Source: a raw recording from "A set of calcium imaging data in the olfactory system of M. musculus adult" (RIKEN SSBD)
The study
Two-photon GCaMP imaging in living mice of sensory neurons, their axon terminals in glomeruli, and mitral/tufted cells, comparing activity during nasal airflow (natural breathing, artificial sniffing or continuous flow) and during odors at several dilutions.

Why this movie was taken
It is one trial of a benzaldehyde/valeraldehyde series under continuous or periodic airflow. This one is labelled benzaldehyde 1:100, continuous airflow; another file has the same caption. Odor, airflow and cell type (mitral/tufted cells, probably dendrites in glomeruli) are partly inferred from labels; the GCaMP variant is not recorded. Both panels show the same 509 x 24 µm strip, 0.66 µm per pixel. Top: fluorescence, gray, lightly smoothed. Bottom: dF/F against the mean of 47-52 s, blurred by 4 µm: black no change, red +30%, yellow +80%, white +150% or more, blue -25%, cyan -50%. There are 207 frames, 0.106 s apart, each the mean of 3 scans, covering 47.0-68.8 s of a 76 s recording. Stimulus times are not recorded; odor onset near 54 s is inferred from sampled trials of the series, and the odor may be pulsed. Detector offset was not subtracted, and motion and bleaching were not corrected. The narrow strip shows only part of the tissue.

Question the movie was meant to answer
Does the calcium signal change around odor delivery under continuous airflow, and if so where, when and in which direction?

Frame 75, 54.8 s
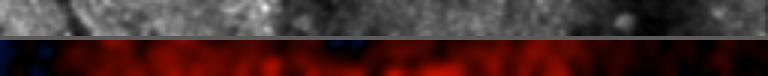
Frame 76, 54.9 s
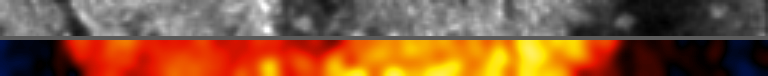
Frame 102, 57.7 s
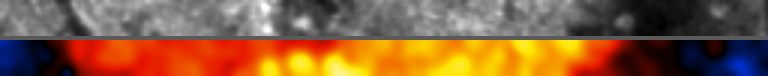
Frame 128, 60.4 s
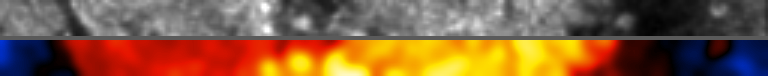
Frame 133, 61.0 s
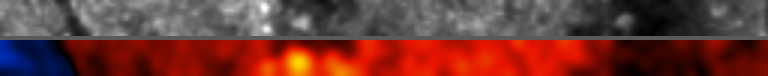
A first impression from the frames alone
Surround neuropil swings nearly opposite to each odor pulse, then overshoots when the pulses stop. Seen in frames and notes: this region falls from about +8 to +3% in the frame where the centre starts to rise. It dips to about -9 to -14% roughly 0.1 s after each central peak and returns toward baseline at each trough. After the last pulse it flips to about +10 to +14% from 61.0 to 62.0 s. Notes say dips, phase and overshoot recur in the repeat trial. Inference: phasic lateral inhibition by periglomerular, short-axon or granule cells, with rebound firing on release, so that a neighbour signals the gaps between odor pulses. What makes it unusual is the speed: a drop and recovery within 0.6 s requires ongoing calcium to be removed, so these tufts would have to be tonically active under airflow. The main alternative is depth movement locked to the pulse valve.

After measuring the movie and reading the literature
Neighbouring patch dips after each odor pulse
In two of two steady-airflow trials, a spontaneously active patch of a mouse's smell centre was dimmed by benzaldehyde and dipped just after most peaks in its odor-excited neighbour, but in the one pulsed-airflow trial it swung in step with the neighbour instead.

What cannot be tested comes first: there is no calcium-insensitive label, no blank-air pulse, no drug and no receptor-neuron recording, so the cause of this swing is unknown. All claims concern one patch, probably in one animal.

The patch at the far end of the strip behaves as a glomerulus of its own, with a border near pixel 224 and one shared phase beyond it. It fluctuates by about 6.5% SD before odor. Valeraldehyde excites it in three of three trials; benzaldehyde lowers its mean in three of three, by 6-15%.

In two of two continuous-flow benzaldehyde trials it also swings at the pulse rate, 1.67 Hz, nearly opposite to the excited centre (141 and 136 degrees; amplitudes 7.6 and 4.5%, off-odor maxima 3.4 and 2.8%). It is lower at the central peak than at the next trough in eight of eight and seven of eight pulses. After odor it rises above baseline in both (+20%, +8%), the second barely beyond its pre-odor range.

Several measurements narrow the original report. The onset drop is no larger than spontaneous falls. Recovery between pulses reaches baseline in four of eight gaps in one trial and none of eight in the other, and dip size does not follow the size of the central pulse. General brightening after odor may add to the overshoot.

Could processing make this? The gray panel was used, not the blurred dF/F. Each frame averages three scans, so a 65 ms lag is below one frame and rests on phase fitting. The 1.67 Hz rate is well sampled; the slower pre-odor rhythm might be aliased. Lateral motion is excluded as the cause: shifts are under 0.1 pixel and the swing map resembles activity maps rather than image gradients. Depth movement is unlikely but was not measured.

The strongest evidence against simple inhibition by the neighbour is the one periodic-flow trial: same odor, more suppression, yet in phase (-18 degrees, nine of nine pulses) and without overshoot. Airflow drives this patch before odor there, so the test is not clean. A weakly excited region under valeraldehyde also swings in antiphase, so antiphase does not prove inhibition.

Interglomerular inhibition and loss of sensory drive remain equally plausible. Phasic inhalation-linked suppression of M/T calcium is known (PMC6597857), and M/T suppression usually accompanies reduced glutamate (PMC8059884). What is left as possibly new is the change of phase with airflow mode, in one trial. The probable source, known here only through PMC12506969, studied odor phase shifts with and without mechanical stimulation and may already cover it.

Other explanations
1. Lateral inhibition by periglomerular, short-axon or granule cells, with rebound: 35-40%. For: dip about 65 ms after C peak; overshoot in 2 of 3 trials. Against: phase not fixed to C, no pulse-by-pulse scaling (r -0.17, -0.02, -0.15), no overshoot in Bz_3. Untested pharmacologically.
2. Receptor-level or presynaptic loss of drive: 35-40%. For: sign depends on odor; airflow drives S before odor in 2 of 2 periodic trials. Against: nothing here measures input.
3. Delayed weak excitation on slow suppression: about 15%. For: region A under valeraldehyde has a positive mean (+14%) yet swings at about 170 deg in 2 of 2 continuous trials, so antiphase alone does not prove inhibition; incomplete recovery (0 of 8 gaps in Bz_1) also fits. Against: 4 of 8 gaps in the main movie do reach baseline.
4. Movement or focus: about 7%. Against: shifts SD 0.05-0.07 px; amplitude after shift regression 7.1 and 5.1%; swing map follows the activity maps. Depth movement is not excluded, since it was not measured.
5. Crosstalk or undershoot from bright C: under 3%. The dark gap between rises with odor.
6. Aliasing or display: under 2% for the 1.67 Hz swing, because C shows the same rate and it is far below the 4.7 Hz Nyquist limit. The 1.2 Hz pre-odor rhythm could be an aliased faster rhythm such as heartbeat; not tested.

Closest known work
Nearest opened: PMC6597857 (passages), GCaMP6f in M/T cells under artificial inhalation; inhalation-linked suppression in 8 of 93 mitral and 5 of 240 superficial tufted cell-odor pairs, also with clean air, detection depending on baseline activity. Same: phasic suppression of ongoing calcium at each sampling cycle. Differs: cells, 0.25 Hz inhalation. Left as new: phase relation to an excited neighbour under odor pulses in continuous flow, and its change with airflow mode.
PMC8059884 (passages): M/T suppression with glutamate suppression, little evidence for lateral inhibition. Differs: indicators, stimulus; no neighbour antiphase in passages read.
PMC7073388 (passages): no counterphase-locked activity between homologous glomeruli; different pairs.
PMC8127944 (passages): M/T glomeruli in plumes, cites rebound after inhibition; no antiphase report in passages read.
PMC12506969 (passages): summary of Iwata 2017.
Abstracts only: PMC7335155 (antagonism in receptor neurons), PMC6397952 (concentration-change M/T cells with ON/OFF-like selectivity), PMC6367436 (strong lateral inhibition scarce).

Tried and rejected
Onset fall as evidence: rejected, within spontaneous range. Full recovery in each gap: rejected, 4 of 8 and 0 of 8. Dip size set by C pulse size: not found, r -0.17, -0.02, -0.15. 'Fast drop makes it unusual': rejected, similar falls precede odor. Lateral motion as cause: rejected. Noise: rejected for the swing (off-odor maxima 3.4, 2.8%). Bleed from C: rejected. Antiphase as a property of suppressed glomeruli in general: rejected, the left-edge region is suppressed (-9.3, -11.8%) but swings about 60 deg behind C, with region A; bleed from A could contribute. First registration script failed, rerun in a check.

